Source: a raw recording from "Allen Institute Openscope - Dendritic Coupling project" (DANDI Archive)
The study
Awake head-fixed mice, free to run on a wheel, view Gabor sequences or natural movies whose learned patterns are sometimes violated, while two depths of visual cortex are imaged together. The collection was made to ask whether coupling between apical dendrites and cell bodies depends on how well visual input matches predictions.

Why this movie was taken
It is one excerpt of many recordings, not chosen for what it shows, and may be uneventful. Female mouse 655580 (Rbp4-Cre;Camk2a-tTA;Ai93, 110 days), posteromedial visual area (PM); GCaMP6f in layer 5 pyramidal neurons brightens as calcium rises with activity. Left: nominal depth 18 µm, aimed at apical dendrites; right: 353 µm, aimed at cell bodies. Contrast is fixed but set separately per panel; bright cells can ghost at the same spot in the other panel. 0 to 50.12 s, 160 frames, each averaging 3 raw frames (about 0.32 s), so faster changes are blurred. Motion-corrected and denoised by the authors; scale not recorded. Movies, with 1 s blanks between: 'Touch of Evil' reversed 0.7-9.7 s; 'flower' forward then reversed 10.7-19.7 s; 'worms' reversed 20.7-29.8 s; 'Touch of Evil' forward then reversed 30.8-39.8 s, then reversed then forward 40.8-49.8 s. Running speed reads 0 throughout.

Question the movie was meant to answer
Does activity in either plane change during the movies, when and where, and do the two planes change together?

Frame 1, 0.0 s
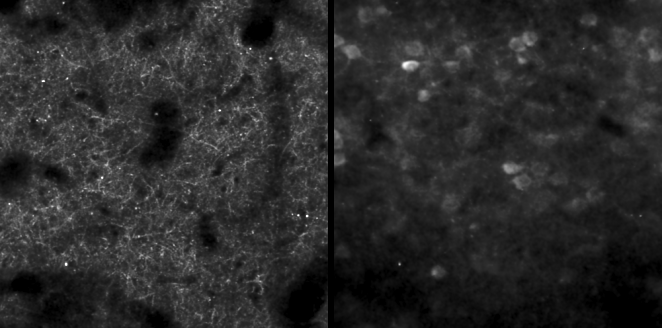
Layer 5 pyramidal neurons span the cortical depth: their cell bodies sit deep, and each sends an apical dendrite toward the surface, where it branches into a tuft. From other work, the soma and basal dendrites mainly collect local and feedforward input, while the tuft receives much of its feedback from other areas. Backpropagating spikes and dendritic calcium spikes can link the two compartments, though a tuft branch may also act locally. Showing PM a series of movies, forward and reversed, lets us ask whether tufts and somata are recruited together.

At this moment, in the blank before the first clip and with the mouse stationary, the superficial plane holds a dense felt of fine processes and small bright puncta, probably tuft branches and spines, interrupted by dark gaps that are probably blood vessels. The deeper plane holds scattered somata, several of them rings because GCaMP6f is largely kept out of the nucleus. One soma is much brighter than its neighbours and a few are moderately bright, so calcium may already be raised in them, but differing indicator expression could look the same in one frame. The planes cannot be matched branch to cell here, so this frame is the baseline for judging later changes.

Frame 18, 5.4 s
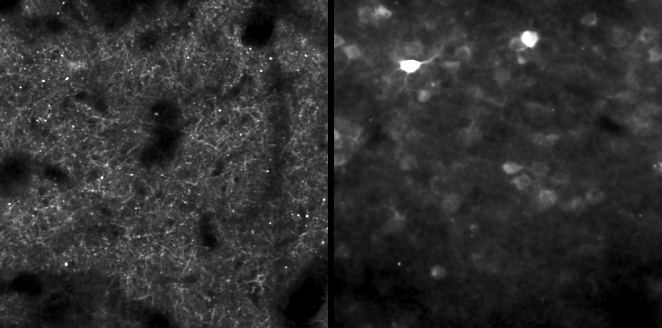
A few layer 5 neurons fire in separate bursts during the reversed 'Touch of Evil' clip, while most somata stay near baseline. By 1.6 s, about 0.9 s after onset, one soma of a close pair and a second soma nearby have filled with calcium. The second fades over about a second. The first starts to fade, refills at 3.2 s and fires a third time at 5.0-5.4 s, so it gives repeated bursts rather than one long decay. At 5.0-5.4 s the cell that was brightest at baseline also lights up along its proximal dendrites, with weaker rises in a few others. Because that cell stayed steady until then, its initial brightness probably reflected expression or resting calcium.

In the tuft plane, a short string of puncta rises by 0.9-1.3 s and fades over about 3 s. A neighbouring cluster flashes only at 1.6-1.9 s, together with a blurred deep soma that does not lie beneath it, so this could be one cell's tuft and soma. There is no field-wide rise. The faint patch at 5.4 s matches the bright soma's position and is probably its ghost, so it is not evidence of coupling. One presentation cannot separate movie-driven from spontaneous firing.

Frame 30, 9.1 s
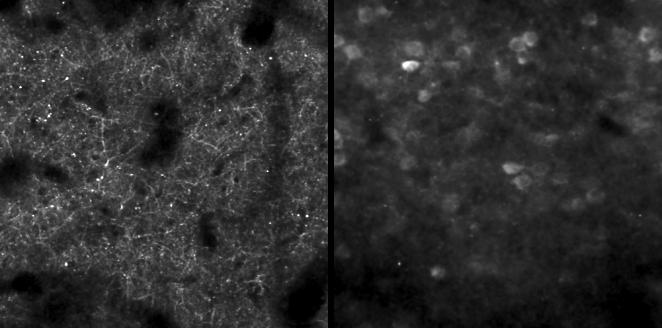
Activity passes to different layer 5 neurons as the reversed clip continues, rather than recruiting the whole population. The two somata active at 5.4 s lose most of their calcium over about 2 s, and the faint superficial patch fades with the brighter one, supporting the ghost interpretation. Two thin, dendrite-like processes in the deep plane brighten at 6.0-6.9 s and then fade, perhaps belonging to cells whose somata lie out of focus. Two neighbouring somata at the edge of the field then fire in turn, one by 7.9 s and the other by 8.5 s; each loses most of its signal within about 0.6 s, suggesting brief bursts.

In the tuft plane, a branching dendrite begins to stand out at 9.1 s, with its branch point and several arms brightening together after staying flat until 8.8 s. Calcium is probably starting to rise across a connected part of one neuron's tuft, through either a backpropagating burst or a dendritic spike. In the deep plane, a compact spot and a blurred soma begin to rise in the same frame. Either could belong to the active neuron, but neither can be traced to the dendrite, so shared timing is all this shows.

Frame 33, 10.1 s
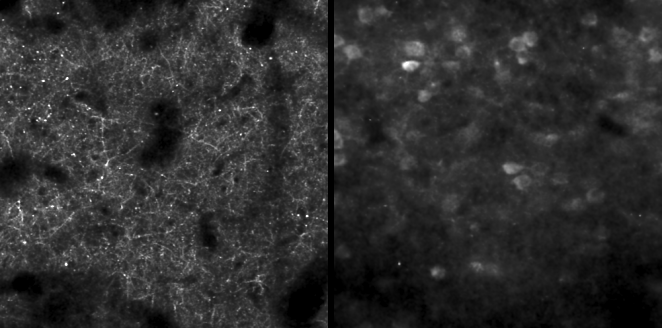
A large part of the superficial dendritic arbor is briefly flooded with calcium just before the clip ends. At 9.5 s the branch point and its long arm light up together with several separate dendrite segments nearby, while the surrounding felt stays steady. They remain bright at 9.8 s, and by 10.1 s have lost about three-quarters of their peak rise. The weaker rise at 9.1 s was therefore the start of this event. Such synchrony fits a dendritic spike or backpropagating burst in one widespread tuft, though neighbouring neurons firing together is possible.

In the deep plane, a compact spot, perhaps an apical trunk in cross-section, and a blurred soma rise at the same time. The spot peaks at 9.5 s. The blurred soma peaks at 9.8 s and has lost about half its rise by 10.1 s, making it the closer match to the tuft's time course. Neither can be traced to the arbor, and the small sliver beneath the branch point is probably its ghost. Two other somata brighten by 9.8 s and stay raised into the blank, so deep activity does not simply follow the tuft's time course.

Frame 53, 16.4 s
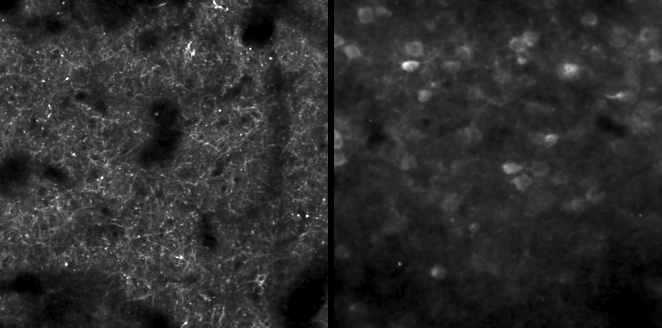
Layer 5 activity flickers in single cells around the start of 'flower', falls quiet for about 3 s, then several cells and tuft branches are recruited at nearly the same time. Calcium left in the tuft clears first: the branching dendrite, still slightly raised at 10.1 s, has sunk into the felt by 11.0 s. The compact deep spot refills at 10.7-11.3 s without the arbor it accompanied at 9.5 s, so the two are not tightly linked.

An edge soma rises from 10.7 s and peaks at 12.0 s, and another cell is bright at 12.3 s but gone by 13.2 s. From 16.1 s two somata brighten, joining a thin deep process that had been rising since 15.4 s. Several short tuft segments light up in the same frames, too sharply localized for a field-wide rise. One of them is the cluster that flashed at 1.6 s, and the blurred, ring-shaped soma that rose with it then rises with it again, so these two may belong to one neuron. They do not overlie each other, so ghosting is unlikely.

The timing, about a second after the clip's probable midpoint reversal, is suggestive, though one presentation cannot show a mismatch response.

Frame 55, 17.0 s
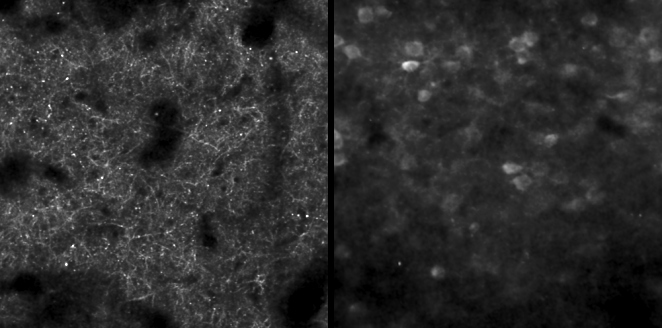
The synchronous event ends as quickly as it began: calcium clears from both compartments, and no new cells or branches clearly take over. The short tuft segments that lit up at 16.4 s have almost all sunk back into the surrounding felt by 16.7 s. The ring-shaped soma still holds over half its peak then and about a third at 17.0 s. The thin deep process and the other raised soma decline more slowly, each keeping more than half of its rise at 17.0 s.

A brief spike burst or dendritic spike that has stopped, followed by calcium extrusion and buffering, would explain the decay. The tuft's faster fall fits other work in which calcium signals rise and decay more slowly in layer 5 somata than in their dendrites [PMC6974354], but it could equally reflect an earlier peak or a smaller event. Because the felt stays sharp and steady, a focus shift is unlikely.

The second half of 'flower' is still playing, so whatever recruited these cells was brief rather than sustained throughout the clip. Shared timing still does not show that they belong to one neuron.

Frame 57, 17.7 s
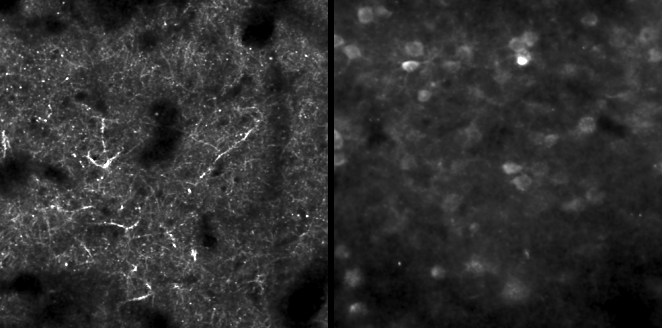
A second, larger burst of layer 5 activity follows within about a third of a second of the last one fading, and it recruits tufts and somata together. By 17.3 s calcium has filled a V-shaped branch point, a long oblique dendrite and many short segments across the tuft plane, most still bright at 17.7 s. The branch point and a few other segments are the ones that lit at 9.5 s, while most segments are new and others from that event stay dark. One arbor may have fired again alongside other neurons, invaded by backpropagating bursts or dendritic spikes. Their onsets are too close to order here.

In the deep plane, one small soma beside a cell pair fills abruptly at 17.3 s and stays bright, while a ring-shaped soma near a vessel and several blurred somata rise more weakly. One of these is the blurred soma that rose with the arbor at 9.5 s. The small soma was silent then, so it is unlikely to be the parent of the shared branches. An edge soma more than doubles its rise by 17.7 s, so recruitment is staggered. A tiny deep spot lies exactly under a bright tuft segment and is probably its ghost; the strong soma has no such superficial match. Joint timing supports coordinated activity, not a traced soma–tuft pair.

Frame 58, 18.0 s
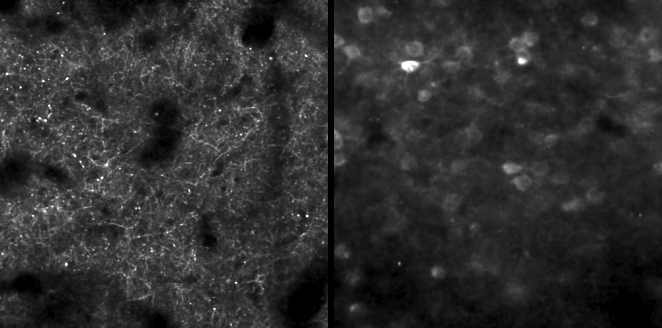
The shared burst breaks apart: the tufts and most recruited somata lose their calcium, while one deep neuron starts firing harder. By 18.0 s the long oblique dendrite and short segments have largely sunk into the felt and the V-shaped branch point is only faintly raised, although a small cluster of puncta near one edge remains bright, perhaps one branch still active. The ring-shaped soma by the vessel, the late edge soma and the blurred somata fade over the same third of a second, so this set rose and fell with the tufts, as backpropagating bursts would predict, though shared input to different cells remains possible.

The neuron that lit its dendrites at 5.4 s does the opposite. Its soma fills strongly and its proximal dendrites show slightly more clearly, probably reflecting a fresh spike burst. No matching large tuft event appears, but its tuft may lie outside the imaged plane. The small soma beside the pair stays bright but has begun to dim.

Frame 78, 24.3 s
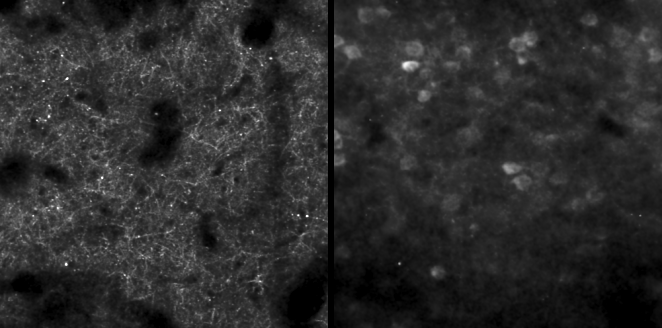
Layer 5 activity becomes sparse again, with single cells and short dendrite segments firing at different times, though one small pairing recurs. The neuron that fired hard at 18.0 s peaks by 18.3 s and returns near its bright resting level by 20.2 s, as the small soma beside the pair fades, so both bursts have probably ended. At 18.9-19.2 s the blurred ring-shaped soma and the tuft cluster that rose with it at 1.6 and 16.4 s rise together a third time, without a larger event around them. This repeated match makes a shared neuron more plausible, although no trunk is traced.

During the blank, a short tuft segment brightens at 20.2 s and one soma of the close pair fills at 20.5 s, so neither compartment needs a playing movie. An edge soma starts rising in the blank, fills by 21.1 s and decays over about 2 s. About 0.7 s after 'worms' begins, a second soma, a compact spot and another small soma brighten at 21.4 s; these may be responses or chance firing. One more tuft segment is raised at 22.1 s.

By 24.3 s both planes are mostly quiet. The new clip has not produced a population-wide response, and isolated tuft segments could reflect local dendritic events or parent cells outside the deep plane.

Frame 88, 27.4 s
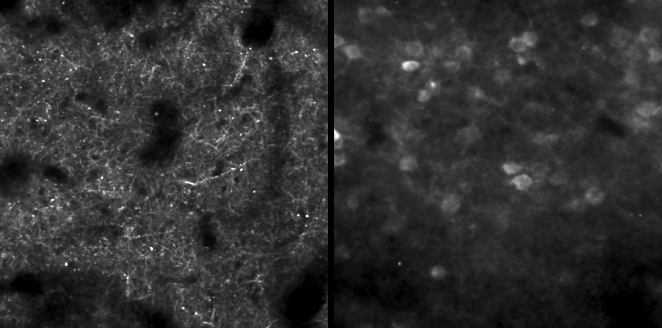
Layer 5 activity builds again midway through 'worms', passing between cells in the deep plane before a broader tuft event. Both planes are quiet until 25.2 s. At 25.8 s one short tuft segment lights up while two blurred clusters in the deep plane rise, but all have faded by 26.5 s. An edge soma, already rising at 25.8 s, fills strongly with an adjoining process, alongside a second soma that soon dims. A third peaks at 26.8 s and is mostly cleared by 27.4 s, as expected after a brief spike burst. In the tuft plane the string of puncta that rose during the first clip brightens again at 26.8-27.1 s, ahead of the rest.

By 27.4 s a long tuft dendrite, a segment near the large vessel and scattered puncta have brightened, probably through a dendritic spike or backpropagating bursts. A compact deep spot, perhaps a trunk in cross-section, and several somata rise too. One is the lower cell of a pair; it lies beneath the brightest stretch of the dendrite, so some ghosting is possible, although each keeps its own shape. The strong edge-soma burst began before this tuft event, without an obvious large tuft counterpart, so recruitment is only partly shared.

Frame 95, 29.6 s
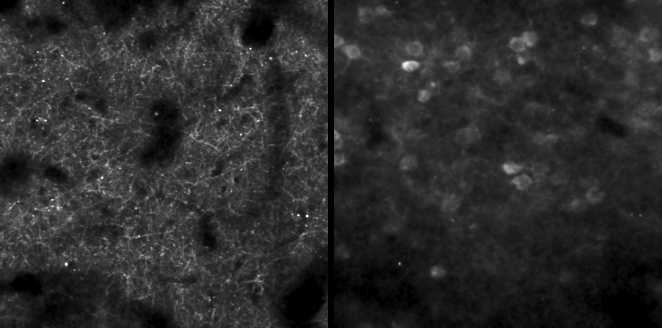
The tuft event ends while some layer 5 somata are still gaining calcium, so the two compartments overlap in time without matching. By 27.7 s the long dendrite and the segment near the large vessel have largely sunk into the felt, yet the lower cell of the pair fills strongly, with short proximal processes. A soma near the edge also fills, a blurred soma rises more weakly, and one short tuft segment at the plane's margin peaks. Because the paired cell brightens after the overlying dendrite has faded, ghosting cannot explain this peak.

That cell could be the dendrite's parent, since layer 5 apical trunks often climb nearly vertically. A later somatic peak could then reflect continued firing or slower calcium dynamics in a large soma, but no trunk is traced and a different neuron may be firing.

The blurred soma fades first. The paired cell and the newly filled edge soma decay over about a second, as expected after short bursts. Apart from weak, brief rises in two other somata at 28.7 s, both planes stay quiet to 29.6 s, so the rest of 'worms' sustains no broad response.

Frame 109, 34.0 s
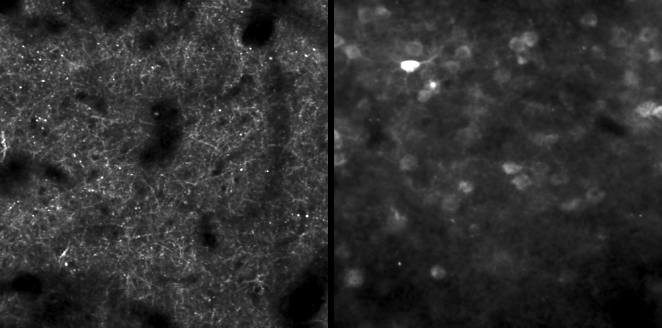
Layer 5 activity stays low through the blank and the first 2-3 s of 'Touch of Evil', then several neurons are recruited almost together. Before that, one soma rises modestly at 30.9-31.2 s, an edge soma at 31.5 s, a blurred deep cluster at 32.2 s, and a soft-edged soma near the edge by 33.4 s. The first two follow clip onset closely, although the first was already slightly raised in the blank, and onset brings no broad response.

Between 33.7 and 34.0 s, the neuron that lit its dendrites at 5.4 and 18.0 s fills strongly again, with calcium visible in its proximal dendrites, probably from a spike burst. A compact neighbouring spot, either a small soma or a trunk in cross-section, starts slightly earlier, as do the edge somata; other weaker somata and a short deep process join.

In the tuft plane, two short, widely separated segments light up, with no field-wide rise. Neither overlies a newly bright soma, so ghosting is unlikely, but their parents are unknown. The event precedes the clip's probable midpoint reversal, so that switch cannot have caused it; movie content or a spontaneous shared drive could have.

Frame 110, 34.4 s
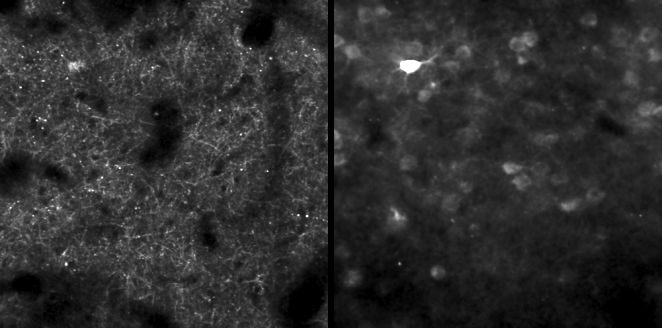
The shared recruitment splits apart within a third of a second: one layer 5 neuron keeps gaining calcium while most of its partners are already clearing theirs. The neuron with the visible proximal dendrites brightens further, and calcium now shows more clearly along several dendrites leaving its soma, probably because its spike burst continued and spikes invaded them. The patch that appears in the tuft plane lies directly over this saturated soma and is most likely its ghost, so it points to a stronger somatic signal, not a tuft response.

The compact neighbouring spot, the edge somata and another small soma dim, as expected after brief bursts. The short deep process instead strengthens, along with a weaker soma, so recruitment is staggered. Both short tuft segments fade, one almost completely, while the strongest soma is still rising. That tuft activity therefore does not follow this soma's time course, though the segments may belong to other neurons.

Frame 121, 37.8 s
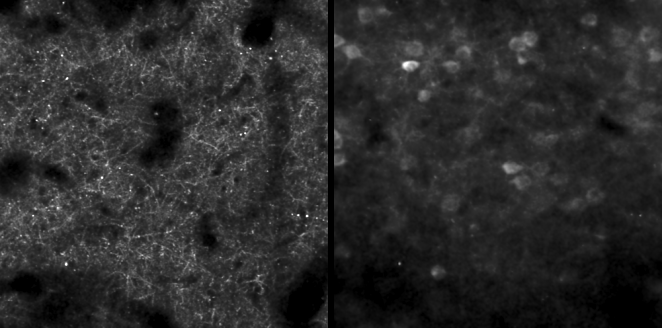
A scattered set of tuft branches fires with little matching rise in the deep plane, the clearest mismatch between the compartments so far. The branches begin to rise at 34.7 s; by 35.0 s a long dendrite, a small branch point and several short segments have filled with calcium, and all are gone by 35.6 s. The one possible deep partner is the weaker soma raised at 34.4 s, which peaks modestly at 34.7 s and is already falling at 35.0 s. The branches could belong to one wide tuft or to several neurons whose parents lie outside the deep plane. In V1 layer 5 cells imaged in both compartments, only about 1% of tuft events lacked a somatic event [PMC6974354], so an unseen or weakly visible parent is likelier than uncoupling.

The strongly firing neuron is meanwhile recovering. Its dendrites and the short deep process dim by 35.0 s, while its soma drains over about 3 s and regains its dark nucleus, as slow clearance after a burst would predict. Its decline during the tuft event makes it an unlikely driver.

Afterwards only isolated activity appears: one soma at 35.9 s, single tuft segments at 36.6 and 37.2 s, and a blurred soma at 37.2 s. The tuft event slightly precedes the clip's probable midpoint, and the reversal itself brings no broad response.

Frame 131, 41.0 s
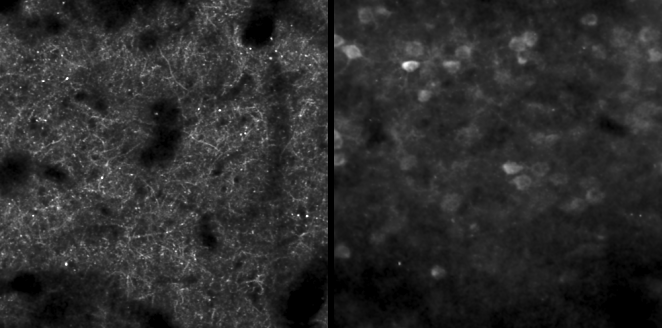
Layer 5 activity stays sparse through the second, reversed half of 'Touch of Evil' and the following blank. Most somata and tuft branches hold near baseline, and the strongly firing neuron has settled at its bright resting level with a dark nucleus, so its burst has been fully cleared. Neither the end of the clip nor the blank recruits a broad response.

By 41.0 s a few elements have risen modestly: the edge soma with visible processes, a flattened soma beside the bright neuron, and another edge soma farther down. In the tuft plane, a thin dendrite beside a vessel and a few puncta stand out slightly more from the felt. Rises this small could be a few spikes or the opening of a larger event, which one frame cannot tell apart, and nothing links the dendrite to any of these somata.

The next clip has been running for only about 0.2 s, and the edge soma was already slightly raised during the blank, so this is not clearly an onset response.

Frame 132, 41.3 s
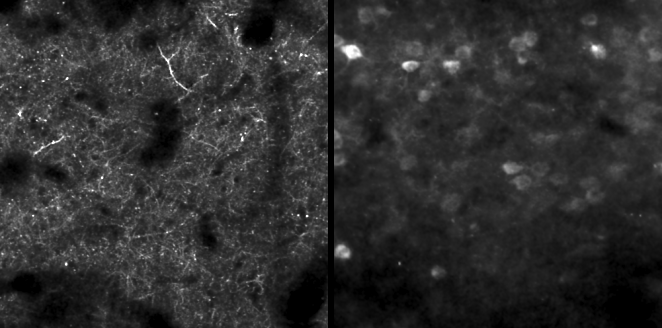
Layer 5 tufts and somata are recruited together about half a second into the reversed 'Touch of Evil'. Calcium fills a forked tuft dendrite along its length, a second dendrite beside a vessel and several short segments near another vessel. These could be one wide tuft undergoing a dendritic spike, or several invaded by backpropagating bursts.

In the deep plane, the edge soma with visible processes fills strongly, as do a soma across the field and another edge soma farther down, while the flattened soma rises less. The usually brightest neuron stays near rest, so recruitment is selective. No bright dendrite overlies a newly filled soma, so ghosting is unlikely.

Recruitment is staggered. The dendrite beside the vessel, the flattened soma and both edge somata had begun to rise at 41.0 s, whereas the forked dendrite and the soma across the field were still at baseline and start together now. Timing alone makes that soma the closest match to the fork, but no trunk is traced. The event fits a clip-onset response better than earlier large ones did, but the edge soma's slight rise in the blank and the single presentation leave spontaneous shared drive possible.

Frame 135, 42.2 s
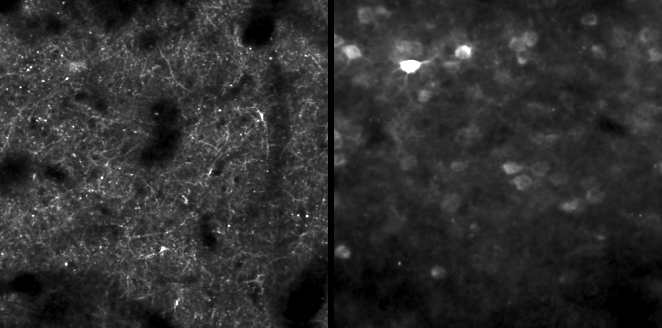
Layer 5 activity hands over from one group of neurons to another within a second. The first group's tuft branches part ways: the dendrite beside the vessel, which also rose first, loses about half of its calcium by 41.6 s, while the forked one stays filled until then and is only faintly raised by 41.9 s. An earlier rise and an earlier fall suggest different neurons, though branches of one tuft with different timing remain possible. The soma across the field stays full and then drops with the fork. The edge somata drain more slowly, and the flattened soma has mostly faded by 41.6-41.9 s.

The neuron with visible proximal dendrites, near rest at 41.6 s, is filling by 41.9 s and saturates by 42.2 s as its dendrites light up, probably through a spike burst. A nearby soma rises with it, from slightly earlier, and a blurred soma more weakly. At 42.2 s a different, scattered set of tuft segments brightens, after these somata's onsets, as backpropagation would predict, but no connection is traced. The diffuse superficial patch over the saturated soma is probably its ghost.

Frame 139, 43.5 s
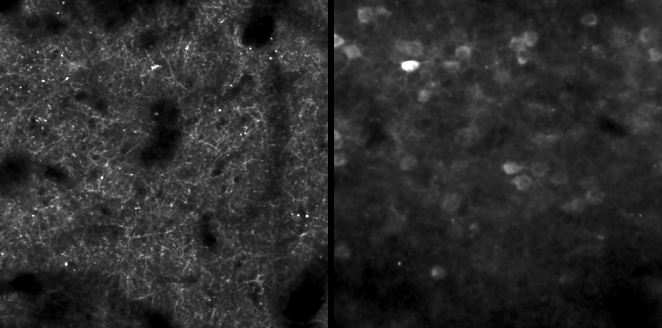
Calcium clears from most of the recruited layer 5 neurons, and a small new tuft event follows in a different place. The bright branch point beside the long vessel stays filled to 42.6 s, while a dendrite at the tuft plane's margin briefly brightens. Both fade by 42.9 s along with the other scattered segments, so these tuft events last well under a second.

The strongly firing neuron drains more slowly: its dendrites dim from 42.9 s, but its soma remains bright at 43.5 s. Its partner soma has lost most of its calcium by 42.9 s. The fading superficial patch over the bright neuron further supports a ghost.

A compact tuft cluster starts rising at 42.9 s, peaks with two small segments at 43.2 s and outlasts them. No bright soma underlies it, so this is probably a local dendritic event or activity from an unseen parent. A soma at the deep plane's edge brightens only at 43.5 s, after the cluster's peak, with nothing linking the two.

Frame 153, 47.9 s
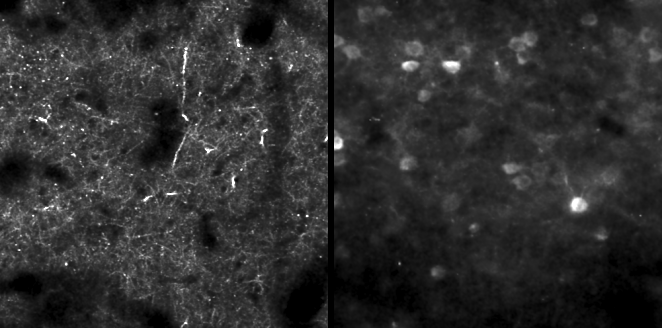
Layer 5 activity falls to a low level after one more somatic burst, then rebuilds into another joint tuft and soma event late in the clip. The compact tuft cluster clears by 44.1 s. The strongly firing neuron is still draining then, but fires again at 44.4-44.8 s, with weaker rises in a deep process and a few edge somata and no broad tuft event. It decays over the next 2 s. Around the probable midpoint reversal, near 45.3 s, neither plane responds broadly.

The deep plane leads: by 47.0-47.3 s a flattened soma, another soma and a compact spot, perhaps a trunk in cross-section, have brightened while the tufts are nearly quiet. At 47.6 s a long dendrite running past a vessel and many scattered tuft segments are about half filled, together with an edge soma, and they peak at 47.9 s. A round soma has only begun to rise at 47.6 s and then saturates abruptly with two thin proximal dendrites, probably through a spike burst.

The tuft signal is thus slightly ahead of the round soma's, but somatic signals rise more slowly in other work [PMC6974354], so this does not order their firing. The edge soma filled at 12.0 and 21.1 s without these branches, so it is not clearly their parent. The bright dendrites do not overlie the newly filled somata, making ghosting unlikely. Backpropagating bursts, dendritic spikes or shared input could all explain this coordination.

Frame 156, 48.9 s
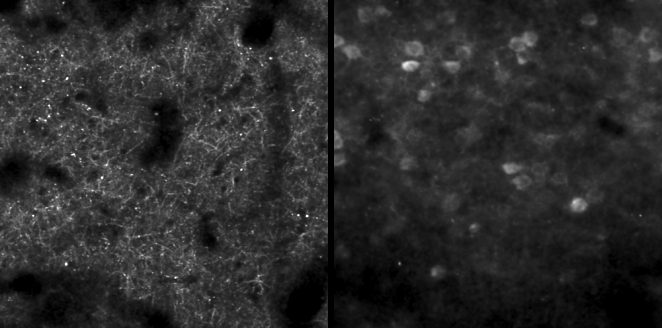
The joint tuft and soma event ends, and layer 5 neurons clear calcium from thin dendrites faster than from the strongest soma. At 48.2 s most tuft branches are still raised, but the lower stretch of the long dendrite and two short segments have already faded more than the rest. By 48.5 s almost all have sunk into the felt. This staggered loss may reflect different neurons, or branches of one tuft with different calibre or calcium load.

The round soma stays saturated to 48.2 s and is still raised at 48.9 s, while its proximal dendrites fade by 48.5 s, much as the tufts do. Thin processes' higher surface-to-volume ratio could explain both, so the soma's longer signal need not mean that it kept firing. The flattened soma and edge soma dim by 48.2 s, and a blurred soma by 48.5 s, while the habitually bright neuron stays near rest. No new group takes over, although the clip is still playing.

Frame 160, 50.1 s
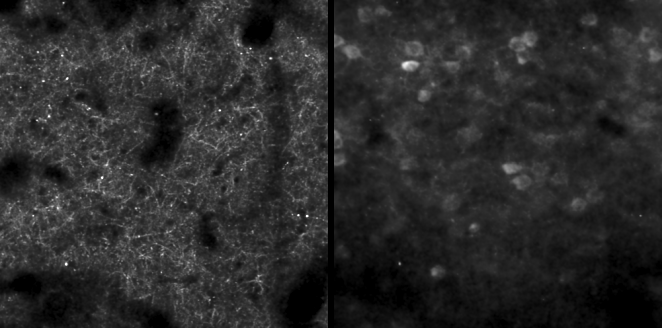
The last burst drains away and layer 5 ends the recording quiet in both planes. The round soma loses calcium steadily from 48.9 s and is a dim ring with a dark nucleus by 50.1 s. That smooth decline over about 2 s, with no second rise, supports slow somatic clearance rather than continued firing. The flattened soma also dims towards rest.

One compact structure in the deep plane, a small soma or a trunk in cross-section, brightens by 49.2 s, peaks at 49.5 s and is nearly back by 49.8 s, probably after a brief burst. No broad tuft event accompanies it; only a few leftover puncta fade. The clip's end, around 49.8 s, brings no clear response, though just one frame follows.

Across the movie, tufts and somata were often recruited together, and one ring-shaped soma rose with the same tuft cluster at 1.6, 16.4 and 19.2 s, the best candidate for a soma–tuft pair. Each compartment also changed without an obvious partner. Single presentations and untraced branches leave both stimulus dependence and true coupling unresolved.

